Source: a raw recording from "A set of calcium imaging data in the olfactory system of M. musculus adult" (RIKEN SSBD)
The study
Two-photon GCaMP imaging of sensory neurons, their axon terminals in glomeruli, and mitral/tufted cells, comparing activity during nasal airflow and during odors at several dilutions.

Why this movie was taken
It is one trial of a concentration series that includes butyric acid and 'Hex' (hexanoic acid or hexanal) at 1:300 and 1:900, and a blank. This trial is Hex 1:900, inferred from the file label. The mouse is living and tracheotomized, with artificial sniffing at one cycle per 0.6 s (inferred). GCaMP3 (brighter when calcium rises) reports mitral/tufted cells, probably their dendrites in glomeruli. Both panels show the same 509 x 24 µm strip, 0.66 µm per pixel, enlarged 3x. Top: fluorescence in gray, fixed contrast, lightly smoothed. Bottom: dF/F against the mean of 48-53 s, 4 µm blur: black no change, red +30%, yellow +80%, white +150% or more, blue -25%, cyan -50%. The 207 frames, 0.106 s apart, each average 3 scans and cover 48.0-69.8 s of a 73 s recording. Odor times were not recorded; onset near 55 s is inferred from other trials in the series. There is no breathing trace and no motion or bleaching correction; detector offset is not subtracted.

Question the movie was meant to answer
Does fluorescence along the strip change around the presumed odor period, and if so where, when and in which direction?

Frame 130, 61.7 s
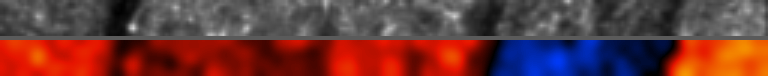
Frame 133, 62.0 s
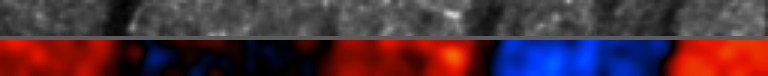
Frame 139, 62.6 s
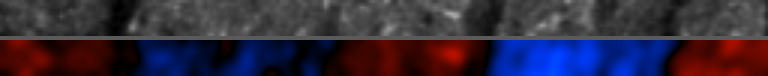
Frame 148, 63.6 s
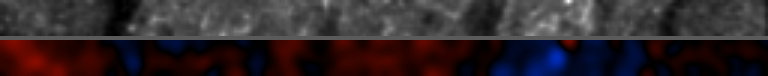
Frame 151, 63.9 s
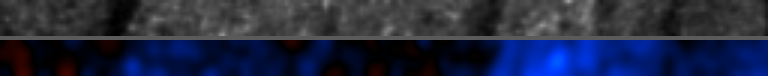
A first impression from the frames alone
A single process stays bright and looks brightest after the strongest glomerulus switches off. Seen: a compact spot here responds more than its surroundings during odor (from 56.4 s). From 61.7 s it stands out in raw fluorescence as a short oblique streak. At 62.0 s the rest of the territory has fallen between sniffs, but the streak stays clearly higher. It is still distinct at 62.6 s and fades by 62.9 s. It was inconspicuous before odor. The notes treat the territory as a unit and do not describe this late phase. Inference: one mitral/tufted or other labelled dendrite may have an offset or persistent response, through release from inhibition, intrinsic plateau activity or slower calcium clearance, while the surrounding tuft follows the sniff. A small focus change bringing a process into plane at the same moment is the main alternative, because another edge process also brightens then.

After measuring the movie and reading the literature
Bright process follows late sniffs, not odor offset
A small bright process in a mouse smell-processing unit responds sniff by sniff through the odor, in step with its unit; in one trial it was unusually strong in the last two or three responses, after a stronger neighbouring unit had fallen silent, but this did not recur in the one comparable trial.

Stated first: the key test came out against a reproducible offset response. The late excess is present in 1 of 2 Hex trials, and the tests that would name the cell or exclude focus (tracing, z-stack) cannot be run.

In this trial the glomerular territories do not stop together. The strongest responder falls after 61.5 s, while its neighbours give two clear further sniff-locked responses near 61.8 and 62.4 s and a small one near 62.9 s. The streak lies in one of those neighbours. It is already brighter than its surround before odor and responds sniff by sniff through the odor. Its gain over the surround is 1.1 to 1.9, depending on the surround and offset chosen, and against the same neuropil it is similar in 2 of 2 Hex trials (1.75, 1.77). So this is a continuing ON response. It seems to appear at 61.7 s partly because its stronger neighbour goes dark (inference).

The first reader was right that it is not a scaled copy in this trial. It reaches +139%, against +124% earlier. Of the last three sniffs, the one starting at 62.1 s exceeds prediction by 33.6 points, beyond all 10 earlier odor sniffs (maximum +12.4); the one before it (+18.6) is only marginal, and the last (+9.5) is within range although its ratio to surround is high. This counts against plain variation, and a low-pass copy of the surround does not explain it either.

With Hex at 1:300 the last three sniffs give +11.0, -2.9 and -2.5, while an ordinary mid-odor sniff gives +20.0. The blank shows no odor-window response. Butyric acid appears to hold the streak up longer, but those pixels clip and the field is displaced. Nor is the streak unique: 40 of 192 overlapping tiles leave their own odor-period range late, and 37 of 192 do so at 1:300.

A lateral movement of 0.26 pixel during the event and 0.55 afterwards is present, but simulated shifts up to 0.5 pixel change the streak by about 1%. Its resting contrast does not rise later. Still, two other small structures brighten near 61.7 s, so axial movement may contribute.

I favour, at 0.6, an ordinary dendrite with large responses following the late sniffs, plus unexplained one-trial variation. Diverse response durations inside one glomerulus are already reported under artificial inhalation (PMC6597857). Only the unrepeated coincidence with the neighbour's stop remains as new. The source paper was not found and is unchecked.

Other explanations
1. Axial focus change contributing to the late excess: about 0.2; untestable without a z-stack. For: an edge process (x 386, y 0) and a spot in the suppressed glomerulus (x 563-571, y 0-4) also brighten near 61.7 s; the spot/glomerulus ratio rises from 1.32 to 1.87 and stays up, and rises from 1.09 to 1.36 in Hex 1:300. A small lateral offset exists: x -0.26 pixel late and -0.55 after, relative to 107-128 (about 0.17 and 0.36 µm), with a control that recovered 0.51 of an imposed 0.5. Against: shifts up to 0.5 pixel change the streak by about 1%; its resting level afterwards is -5% and its contrast to surround 24.3 vs 28.2 before, not raised. Hex 1:300 shows a similar offset without streak excess.
2. True offset response or release from inhibition when the strongest glomerulus stops: about 0.08. For: streak and territory peak just then in Hex 1:900. Against: the same glomerulus stops in Hex 1:300 with no excess; the signal is a continuation of sniff-locked ON activity. No manipulation tests it.
3. Slow calcium clearance or persistent firing special to this process: about 0.12. For: it lags neuropil by 0.3-0.6 frame in Hex 1:900 and 0.2 in Hex 1:300, and outlasts neuropil in both butyric trials. Against: no late excess in Hex 1:300; butyric traces clip and were not realigned; a low-pass copy does not fit.

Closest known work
Nearest: PMC6597857 (opened, passages): two-photon, artificial inhalation, mouse; mitral/tufted cells, even sister tufted cells of one glomerulus, differ in latency and duration. Same: different time courses inside one glomerulus. Differs: single inhalations at 0.25 Hz, identified somata, no comparison with a neighbouring glomerulus stopping. Left as new: only the one-trial coincidence seen here, unrepeated.
PMC5890244 (opened, passages): sister M72 mitral/tufted cells temporally diverse; spikes, awake, first sniff.
PMC13066794 (opened, passages): OFF ensembles in mitral/tufted glomerular dendrites, release from inhibition proposed; whole glomeruli, awake, OFF anticorrelated with ON.
PMC3578271 (opened, passages): juxtaglomerular OFF cells (3%); somata.
PMC8059884 (opened, passages): glutamate drive can decay slowly after offset; glomerular input.

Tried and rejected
Lateral drift: a first registration recovered x well but y poorly; a second recovered both and found up to 0.55 pixel in x in the Hex 1:900 trial, too small to matter by simulation. Clipping: no clipped streak pixels in the main movie; 516 and 545 in the butyric movies. Scaled copy and low-pass models both rejected for this trial. Focus index from texture: could not date a step, because suppression also changes texture. Uniqueness: rejected. A first script failed and was rerun.
Processing: each frame averages 3 scans and is lightly smoothed; that blurs sub-0.1 s timing and mixes streak with surround, but applies equally to both and cannot create a difference lasting about 1 s. The excerpt covers both sides of the event. The dF/F baseline and offset rescale each region by a constant and do not create a late change. A single plane leaves axial movement open.

